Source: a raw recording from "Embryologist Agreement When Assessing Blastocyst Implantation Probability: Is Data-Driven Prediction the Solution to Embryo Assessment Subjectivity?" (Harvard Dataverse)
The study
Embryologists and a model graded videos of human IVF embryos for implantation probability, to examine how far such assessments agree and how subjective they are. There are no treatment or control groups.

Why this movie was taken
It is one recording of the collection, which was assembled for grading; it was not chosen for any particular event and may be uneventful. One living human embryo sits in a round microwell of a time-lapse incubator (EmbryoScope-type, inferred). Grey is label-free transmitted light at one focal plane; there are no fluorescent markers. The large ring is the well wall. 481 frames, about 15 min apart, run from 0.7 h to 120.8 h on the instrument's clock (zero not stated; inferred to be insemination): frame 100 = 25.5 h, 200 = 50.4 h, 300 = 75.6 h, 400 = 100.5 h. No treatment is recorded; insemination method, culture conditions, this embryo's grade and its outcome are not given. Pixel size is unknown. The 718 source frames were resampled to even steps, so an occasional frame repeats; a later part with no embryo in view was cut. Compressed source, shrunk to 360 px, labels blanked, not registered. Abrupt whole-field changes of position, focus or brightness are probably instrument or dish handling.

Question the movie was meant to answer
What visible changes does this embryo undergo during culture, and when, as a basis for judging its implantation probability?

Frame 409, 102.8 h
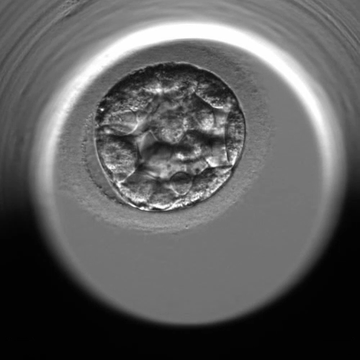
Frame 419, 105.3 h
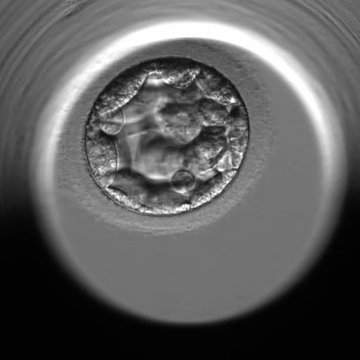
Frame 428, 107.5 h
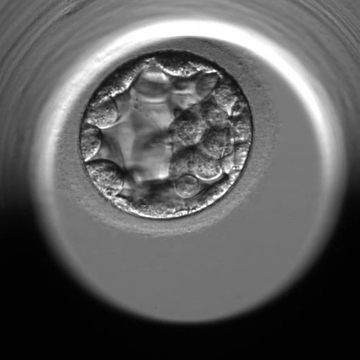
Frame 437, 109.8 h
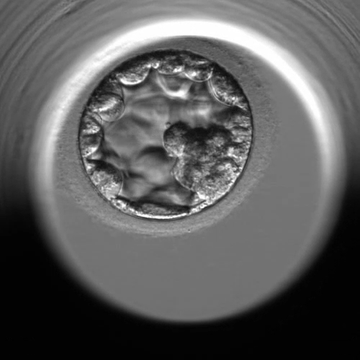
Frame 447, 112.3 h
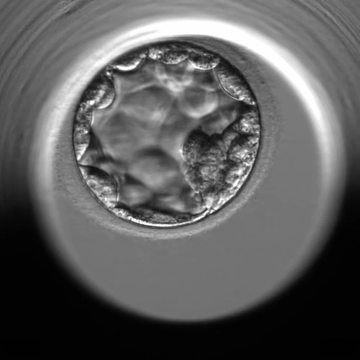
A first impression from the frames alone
The cavity returns on the opposite side after the collapse, so the apparent embryo axis flips. Seen: at about 96.3-96.8 h the first broad cavity lies against flattened outer cells on the side away from the fragments, with large rounded cells massed on the fragment side. After the near-total collapse, the main cavity at 105-107 h is on the fragment side. The inner cell clump, and by 109.8 h the dense inner cell mass, sits where the first cavity had been. The notes describe each state but not the reversal. Inference: either the first lumen does not fix the axis and refilling can begin at a new site, or the embryo turned inside the zona while it was shrunken. Known: early lumens coarsen and compete, so a collapse could reset which one wins.

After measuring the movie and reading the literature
A human embryo's cavity collapses, then returns opposite
In one of four human IVF embryos examined, the first fluid cavity seen opened on the right and emptied within about half an hour; the cavity that replaced it started near the middle and spread left, while the inner cells gathered where the first had been, without the embryo turning in the image plane.

First, what could not be tested: there is one focal plane, so a larger lumen hidden above or below at 96 h, or a slow roll of the embryo, cannot be excluded. The event was seen once, in one of four embryos.

Within that limit the observation holds. This embryo opens its first broad cavity at the upper right at about 95.8-97 h, bounded by flattened outer cells, with large round cells massed opposite. The cavity empties within about half an hour, leaving slits. From about 99.5 h several lumens reopen; the largest is low and central, with smaller ones still on the right. Over the next five hours the central lumen grows leftward and upward and the right-side gaps close. By about 109 h a compact inner cell mass lies against the right/lower-right wall, where the first cavity had been, and stays to the end. A later partial contraction at about 115 h does not move it.

Measured with a low-texture mask, the cavity centroid goes from -21 deg to -177 deg around the embryo centre. The change survives five thresholds and agrees with unblinded hand outlines, though the mask captures only part of each lumen. Drift is at most half a pixel per frame.

In-plane turning is argued against. Rim texture matches best near zero rotation at all 20 single steps through the collapse, with a net shift of about -9 deg, and the estimator recovers applied rotations. But the inner band is weak, the outer band may include static zona, and matches beyond about two hours fall to noise, some at large angles.

'Flip' needs softening. The second cavity began centrally among several lumens, and a central cleft was visible before the collapse. I favour a reset of lumen competition, about 65%, mechanism inferred. Inner cells do shift right, but the right wall moves too; roughly 8-10 px remains after allowing for expansion (my arithmetic).

The reversal was absent in three other embryos. CXTQ_1463 shows a related event without total collapse: the smaller of two lumens, on the right, is lost and the inner cell mass ends there. Two others contract early and refill without reversal.

The record does not mention the event; the source paper could not be read. Early human collapse is documented, reversible lumen coarsening is modelled, early growth-and-collapse cycles are reviewed, and in mice late collapse can re-seat the inner cell mass. What remains is one apparent side switch in a human embryo: a candidate for scoring across the deposit, not a rule.

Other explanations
1. In-plane half-turn inside the zona: argued against by stepwise rim tracking with a positive control; about 3%.
2. Out-of-plane roll: an abrupt flip is argued against by every 15-min rim match; a slow roll over 3-4 h is not excluded at a single plane; about 14%.
3. A left or central lumen was already the larger one out of focus before collapse, so the axis did not reverse: a central cleft is in view at 378-382 and the round cells on the left could hide a space above or below; untestable here; about 17%.
4. Drift, focus, repeated frame or splice: rejected; under 1%.
5. The old fragments set the cavity side: no evidence; one embryo, and the fragments lie on the side that the second cavity, not the first, occupied.

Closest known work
Nearest: PMC11247853 (opened, passages), human time-lapse; 5.6% of blastocysts collapse only before full blastocyst formation and 3.1% both before and after. Same: early collapse and refilling. Differs: measures size, time and ploidy; cavity side not found in the passages read.
PMC8445475 (opened, passages): theory of lumen coarsening in which the direction can be reversed or the final site biased by local pumping. Same: proposed mechanism. Differs: model; no re-siting after collapse in a human embryo in the passages read.
PMC9860129 (opened, passages): review; mouse microlumens coalesce, and the blastocoel is believed to cycle through growth and collapse before stabilizing. Differs: no side switch in the passages read.
PMC5383253 (opened, passages): mouse; after collapse of the hatched part, the ICM adheres to trophectoderm opposite the hatching site. Same: collapse relocates the ICM. Differs: mouse, late, during hatching.
PMC6912163 (opened, passages): mouse; multiple fluid pockets coalesce to form the abembryonic pole; serial deflation. Differs: no axis switch in the passages read.
Dumortier et al. 2019 (Science) is cited in these papers; not opened.
Left as new: only the apparent side switch of the cavity after an early collapse in one human embryo.

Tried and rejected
First lumen mask on an automatic embryo outline failed: it included the zona and missed visible cavities; replaced by a fixed circle with varied threshold and hand outlines. Long-gap rim matching decayed to chance, so it is evidence neither for nor against rotation. Raw optical-flow displacement as proof of pushing was set aside, because the right wall moves about as far. Other focal planes do not exist here. The last literature search was refused (limit).

